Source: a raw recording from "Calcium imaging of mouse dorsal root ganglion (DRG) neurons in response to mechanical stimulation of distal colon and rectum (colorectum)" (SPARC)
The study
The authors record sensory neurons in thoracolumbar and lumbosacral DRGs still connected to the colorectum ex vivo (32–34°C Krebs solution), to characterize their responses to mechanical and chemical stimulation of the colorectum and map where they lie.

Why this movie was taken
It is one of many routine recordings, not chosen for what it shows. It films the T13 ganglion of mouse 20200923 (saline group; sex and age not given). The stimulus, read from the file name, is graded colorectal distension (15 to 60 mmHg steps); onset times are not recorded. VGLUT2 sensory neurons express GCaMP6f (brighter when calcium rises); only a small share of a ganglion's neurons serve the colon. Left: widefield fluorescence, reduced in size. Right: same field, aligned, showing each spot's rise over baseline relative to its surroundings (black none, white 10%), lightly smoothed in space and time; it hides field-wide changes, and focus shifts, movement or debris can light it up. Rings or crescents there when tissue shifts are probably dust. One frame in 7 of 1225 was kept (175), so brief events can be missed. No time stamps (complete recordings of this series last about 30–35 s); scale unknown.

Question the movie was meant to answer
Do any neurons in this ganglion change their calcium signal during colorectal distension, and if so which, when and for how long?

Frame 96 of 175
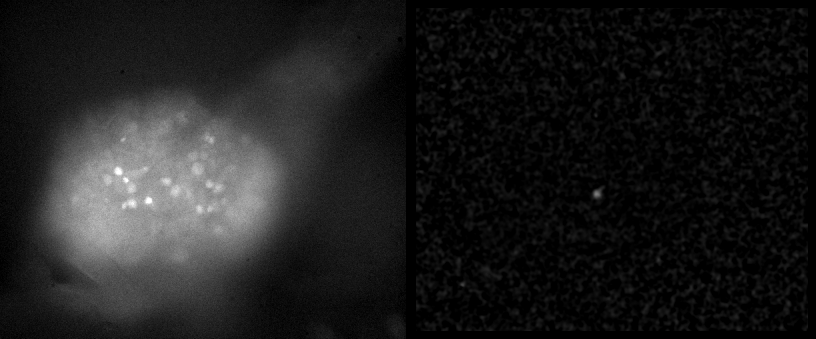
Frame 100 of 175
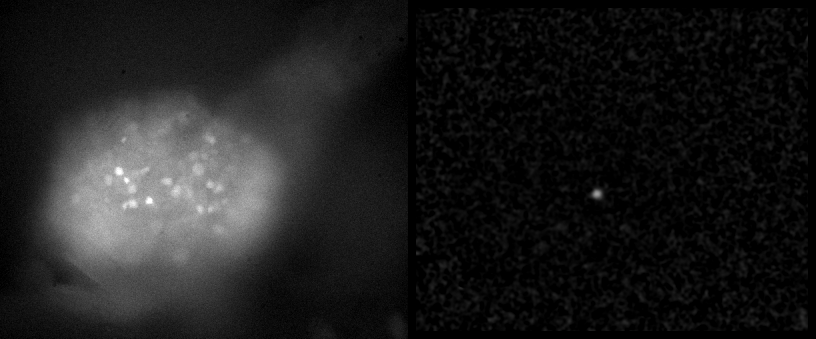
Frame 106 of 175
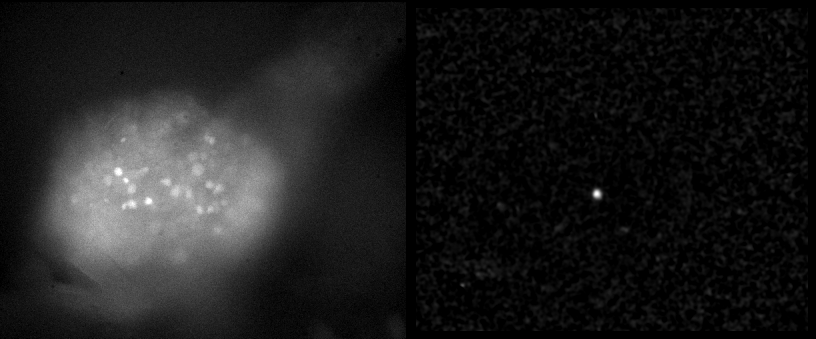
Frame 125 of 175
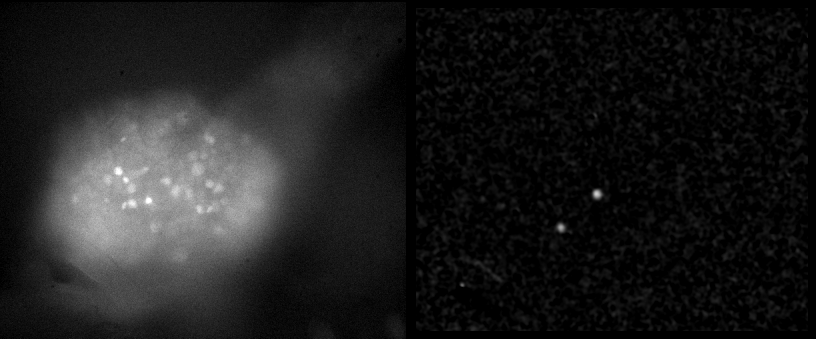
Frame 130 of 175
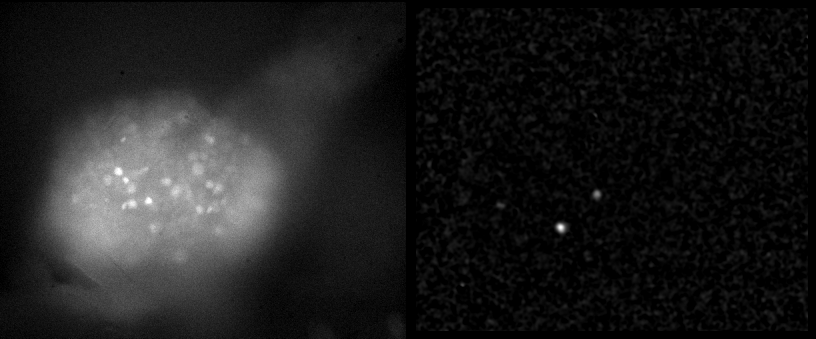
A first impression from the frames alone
Several sources begin or strengthen within about two seconds, as if they share one drive. Seen: the first neuron climbs to its highest level (about 16-18%) around frames 105-110. In the same window faint patches appear at the sites of the later second and third sources (frames 105-106), and the fourth patch flickers at frame 110. Before this, only one cell was convincingly active. Inference: near-coincident recruitment of sparse cells among silent neighbours is more likely to reflect a common input, such as a pressure step crossing several thresholds, than independent spontaneous firing. Slight tissue movement occurs at the same time and could contribute to the weakest patches.

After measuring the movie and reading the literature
Near-coincident ganglion signals, but no shared trigger shown
Three of four spots in a gut-connected sensory ganglion do brighten within a few seconds of each other, but only one of the four starts just after the pressure step we infer, and the overlap is no tighter than chance.

Sensory neurons serving the colon are few, so when several brighten together it is natural to suspect that the gut was simply stretched harder. The first reader saw this at frames 100-118 of a T13 ganglion.

The test that matters came out against it. In the seven frames after the pressure step I infer, 1 of the 3 later sources rises beyond controls (the fourth patch, z 4.9); the third (z 2.2) and second (z -0.4) do not. The first neuron is already climbing, from frame 98. Rises this many per source fall into as tight a window in 65% of circular shifts, a weak test with so few events. Full-rate frames, a pressure log and a repeat were not available.

The signals themselves are mostly real. Three of four sources strengthen as described. The first neuron reaches 16-18% at frames 105-112. The third source and fourth patch pass every one of 318 control sites, but both were already raised at 84-90. The second has a faint shoulder from about 91 and a main climb from 110. A focus and position jump at 105-106 may add to the weak patches, although the fourth survives motion regression.

The stimulus is inferred. Dust moves in the deposited stack, evidently because it was stabilised; tissue minus dust shows four box-like displacements. A labelled distension movie from another mouse nearly shares the schedule, with growing amplitude. The methods describe four 5-s steps, so I place the last at 105. Nothing recorded confirms it.

Some results go against a fully independent reading. A step does seem to fall in the window. Across the release of the third step, the first, second and third sources all rise (z 16.0, 3.0, 2.9; control maximum 2.9), so a shared release response remains possible, about 10%. Against it, the second and third had begun earlier, and the first neuron falls at the next release. Its main upstrokes recur every 15-18 frames, but that regularity depends on leaving out two weak maxima, and the interval is half the step cycle. Rhythm and protocol locking are therefore both open.

An L6 movie shows what joint recruitment can look like: 6 of 9 chosen bright sites rise at 109-111, unregistered and of probable stimulus. It is one of five movies opened.

Recruitment by threshold in T13 is in the source paper (PMC7991386). What is seen is overlap among a few sources in one run; its cause is untested. A single step driving all four is unlikely, about 7%.

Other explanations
1. One pressure-step onset recruits all four, about 7%. For: inferred step at 105, with D at 105 and B at 110. Against: 1 of 3 later sources rises in the next 7 frames; A leads by about 7 frames; P 0.65.
2. Release of the third step (about 98.5) starts A, B and C together, about 10%. For: steps across release are A z 16.0, B 3.0, C 2.9, with control maximum 2.9; C also z 4.3 at the previous release, and C's rises follow releases in 2 of 3 (P 0.06). Against: A's rises follow releases in only 3 of 8 (P 0.14); B's shoulder begins about 91, C creeps from about 59; at the fourth release A falls (z -7.1), C is z 1.2; D shows nothing at releases.
3. The strongest step recruits D and, with a 1-s delay, B; A is separate, about 18%. For: step-4 means B 6.2%, D 2.5%. Against: D was already up at 84-90 and falls while displacement lasts; B's largest growth includes the release (z 14.4).
4. Focus or movement produces the weak patches: about 25% for D, 15% for C (overlaps the best explanation). For: sharpness +3% and tissue jump at 105-106, dust dipoles in the field, D elongated. Against: 0 of 318 controls exceed 4 z; D survives linear and quadratic shift regression; correlation with motion is 0.27 for D and 0.20-0.26 for C. The regression cannot remove a focus change that shift does not track.
5. A is rhythmic by itself or follows gut contraction, about 50% as the cause of A's timing. For: upstrokes continue after the last step; a 20200618_T12 soma fires every 9-26 frames. Against: A is silent until 52, and its interval is about half the step cycle, so protocol locking is not excluded.
6. Stray light from A, under 5%: patches are discrete.

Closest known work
Nearest opened: PMC7991386. Same laboratory, preparation and stimulus; 456 colorectal neurons classed by pressure response, T13 included; no shared-onset test found. PMC6513768 (opened in part): 791 lumbosacral afferents, same steps, Fig 3B traces, high-threshold units; different ganglia. Left as new: nothing established; only A's unexplained timing in one run. PMC11017743 (not opened, search 16): spontaneous calcium transients in L4 ganglion neurons, relevant to rival 5. PMC4602093 (not opened, search 30): satellite glia and gut pain, a coupling lead only.

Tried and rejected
Registration jumps at 98, 105 and 133 reflect earlier stabilisation of the deposited stack: dust moves, and tissue minus dust is smoother. A was not found in the Lyr1 plane (r 0.30 at the same place, 0.38 best elsewhere, map SD 0.10), so there is no independent confirmation. Lyr1 and Lyr2 share motion (dx r 0.84), but a repeated programmed protocol would look alike, so simultaneity is not claimed. Lyr1 has its own large motion at 118-131 absent here. Stacked-panel movies were first split wrongly and redone; no dust-corrected motion exists for them.
Could processing create it? The right panel's local subtraction and smoothing can light up moving tissue and spread onsets, but the rises are also in the left panel, which was re-registered. Keeping 1 frame in 7 limits onset precision to about 0.2 s and hides brief events. It cannot by itself make A's rise, but with the original stabilisation and focus jump it could contribute to C and D. Circular-shift tests use 3-6 rises per source and have low power; onset fits depend on the chosen windows.

